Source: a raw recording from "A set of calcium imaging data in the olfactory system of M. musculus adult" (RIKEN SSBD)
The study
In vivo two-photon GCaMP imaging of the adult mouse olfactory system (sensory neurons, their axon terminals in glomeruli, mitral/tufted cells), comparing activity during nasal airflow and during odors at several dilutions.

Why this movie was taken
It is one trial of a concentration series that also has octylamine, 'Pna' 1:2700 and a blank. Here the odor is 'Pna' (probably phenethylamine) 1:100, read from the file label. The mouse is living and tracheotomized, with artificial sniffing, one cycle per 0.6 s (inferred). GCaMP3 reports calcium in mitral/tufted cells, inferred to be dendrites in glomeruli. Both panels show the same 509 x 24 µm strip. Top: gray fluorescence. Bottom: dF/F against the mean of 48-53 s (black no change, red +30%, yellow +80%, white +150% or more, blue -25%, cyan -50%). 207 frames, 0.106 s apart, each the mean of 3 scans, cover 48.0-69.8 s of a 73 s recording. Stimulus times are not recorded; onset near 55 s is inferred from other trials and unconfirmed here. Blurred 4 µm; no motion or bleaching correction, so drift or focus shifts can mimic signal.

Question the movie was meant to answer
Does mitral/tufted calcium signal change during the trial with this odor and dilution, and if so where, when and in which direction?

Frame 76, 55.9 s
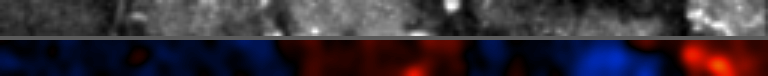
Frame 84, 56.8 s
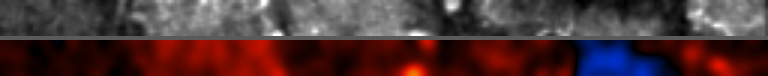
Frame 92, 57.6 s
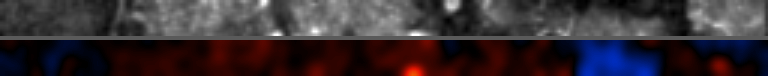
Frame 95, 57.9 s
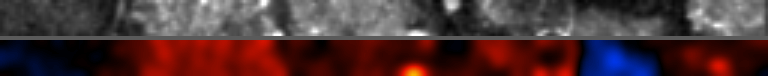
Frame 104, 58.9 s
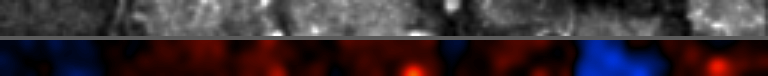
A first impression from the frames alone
Odor abolishes the airflow rhythm as well as lowering calcium, and the rhythm returns amplified. Frames show a flat negative plateau from 55.9 to 61.0 s with no sniff pulses while neighbours keep pulsing. Recovery begins at 61.3 s, and crests at 62.1 and 65.1 s exceed the resting ones. Losing the modulation points to lost drive. Inference: Pna either blocks the mechanosensory or basal activity of these sensory neurons, or recruits complete presynaptic or dendritic inhibition. The rebound fits inputs recovered during silence or post-inhibitory excitability.

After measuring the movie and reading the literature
Strong odor silences one glomerulus's sniff rhythm
In one mouse's olfactory bulb, a small signal hub that pulses with every artificial sniff fell flat for about five seconds in the single trial with this strong odor, while four of five other regions in view kept pulsing, and its pulses came back about one and a half times larger for a few seconds.

What could not be tested comes first: there is no imaging of sensory terminals, no inhibitor block, no recorded sniff or odor trace and no repeat trial, so cause and site remain inference. Everything below is one glomerulus-like patch in one mouse, over five trials.

What is seen is clear. At rest the patch pulses at 1.67 Hz with the artificial sniff. During 'Pna' 1:100 its mean falls 26% and its sniff amplitude falls to 0.02 of resting, no more than at unrelated frequencies; allowing a changed frequency gives 0.04. Four of five other regions keep or increase their pulses; the far-left one does not. Motion, clipping, duplicated frames and three-scan averaging do not explain it.

The strongest wording, loss to noise level, holds in 1 of 5 trials. 'Oca' 1:100 keeps a significant 0.14 and Pna 1:2700 keeps 0.43. Blank and 'Oca' 1:2700 show no loss. Pulses are 1.4-1.7 times resting afterwards in the 3 reduced trials and not in the other 2. The crest at 65.1 s that the first reader named is almost ordinary.

I read lost rhythm and lowered mean as mostly one event, since pulse size follows cycle mean, as if inhibition removed the drive behind both. The fit is approximate, and GCaMP3 may hide weak residual activity.

I cannot place the inhibition. In two trials it begins in the sniff that excites another region, and published suppression in mitral/tufted glomeruli scales with neighbours' excitation. Yet in Pna 1:2700 it comes a sniff before any visible excitation, and in 'Oca' 1:2700 strong excitation of a nearby region brings no suppression. Inhibition of the sensory neurons is equally likely. Depolarization block is less so, because no excitation comes first.

The rebound as a consequence of silence is weak. A nearby region that was excited, not suppressed, also has enlarged pulses after odor in 4 of 4 odor trials, and the suppressed far-left region does not rebound in 'Oca' 1:100. Other regions lose their rhythm in other trials or after odor, so odor changes sniff coupling widely in this strip; this patch is the extreme case, not a unique one.

The nearest paper I opened, PMC11908152, already shows dose-dependent suppression of single mitral/tufted glomeruli. What is left as new is the fall of the rhythm below detection in one patch and its enlargement afterwards. The likely source paper, Economo 2016 and Inagaki 2020 were not readable, so even that may be in print. I score it as a real, well-measured new case of a known kind.

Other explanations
1. Odor inhibits the sensory neurons themselves, about 43%.
For: explains joint loss of rhythm and mean, dose grading with Pna, and onset before visible excitation in Pna 1:2700. PMC7335155 notes inhibitory responses in glomeruli and cites Inagaki 2020 by title.
Against: nothing decisive; inputs were not imaged.

2. Depolarization block or receptor saturation, about 8%.
For: 'Oca' goes from no suppression at 1:2700 to near silence at 1:100.
Against: no initial excitation in the three suppressed trials. The 'Oca' 1:2700 rise (+17%) is not cleanly beyond the blank's +8%.

3. Local focus or motion shift, about 2%. Against: checks. Axial shift was not measured directly.

4. Airflow stopped, under 1%. Against: 4 of 5 other regions pulse.

5. Indicator floor: GCaMP3 reports weak activity poorly, so "abolished" means below detection.

Rebound: recovered inputs, post-inhibitory excitability or odor-offset excitation.
Against a post-inhibitory cause: mid, which is excited and not suppressed, also has enlarged pulses after odor in 4 of 4 odor trials (2.17, 1.26, 1.37, 2.39); far-left is suppressed in 'Oca' 1:100 and does not rebound (0.15).

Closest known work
Nearest opened: PMC11908152. Same: two-photon imaging of mouse mitral/tufted glomeruli; individual glomeruli suppressed by odor, more at higher dose (type D, 14% of 915), odor-specific. Differs: awake, free breathing; the passages read do not describe loss of a sniff-locked rhythm or enlarged pulses afterwards. What is left as new: the fall of the sniff rhythm to noise level in one glomerulus in one trial, and the after-odor enlargement.

PMC6597857 (opened): artificial inhalation at 0.25 Hz, GCaMP6f; odor-evoked suppression present but rare. No rhythm loss in the passages read.

PMC7378796 (opened): sniff-locking of sensory and mitral/tufted cells; cites Iwata 2017. Background.

PMC7335155 (opened): mixture antagonism in sensory neurons; mentions inhibitory responses in glomeruli.

PMC4219419, PMC7073388 (opened): no matching result in the passages read.

PMC6474342 (Economo 2016): not in the open collection. Inagaki 2020: not opened.

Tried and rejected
Rejected as the cause: rigid motion and clipping, airflow stop, rhythm hidden by noise or a changed frequency, bleaching (signal returns above rest), a general odor-valve effect (blank rises in this patch).

Data handling: averaging 3 scans passes 95% of a 1.67 Hz signal (Nyquist 4.7 Hz), so it cannot erase the rhythm in one patch and window; no duplicated frames; display mean and median give the same answer. Excerpting to 48-69.8 s and to one 24 um strip hides the airflow-off baseline, late recovery and glomeruli outside view.

Against my reading, all from a check unless noted:
- 'Oca' 1:100 keeps a significant residual rhythm (0.14), so abolition is not general to high dose.
- Other regions also lose rhythm in some trials: far-left in Pna 1:100 (0.50), 'Oca' 1:100 (0.17), 'Oca' 1:2700 (0.51); c1 in 'Oca' 1:100 (0.57); last in 'Oca' 1:2700 (0.30) and Pna 1:2700 (0.60); c2 in Pna 1:2700 (0.62).
- After odor, c2 falls to 0.08-0.36 in 4 of 4 odor trials and c1 to 0.23-0.85, the opposite of rebound.
- Mid has enlarged pulses without suppression.
- The blank is not inert: c1 1.86 and +36% in the odor window.
- The amplitude-mean line extrapolates to zero at 66-68, below the floor of 75, so "one event" is approximate.

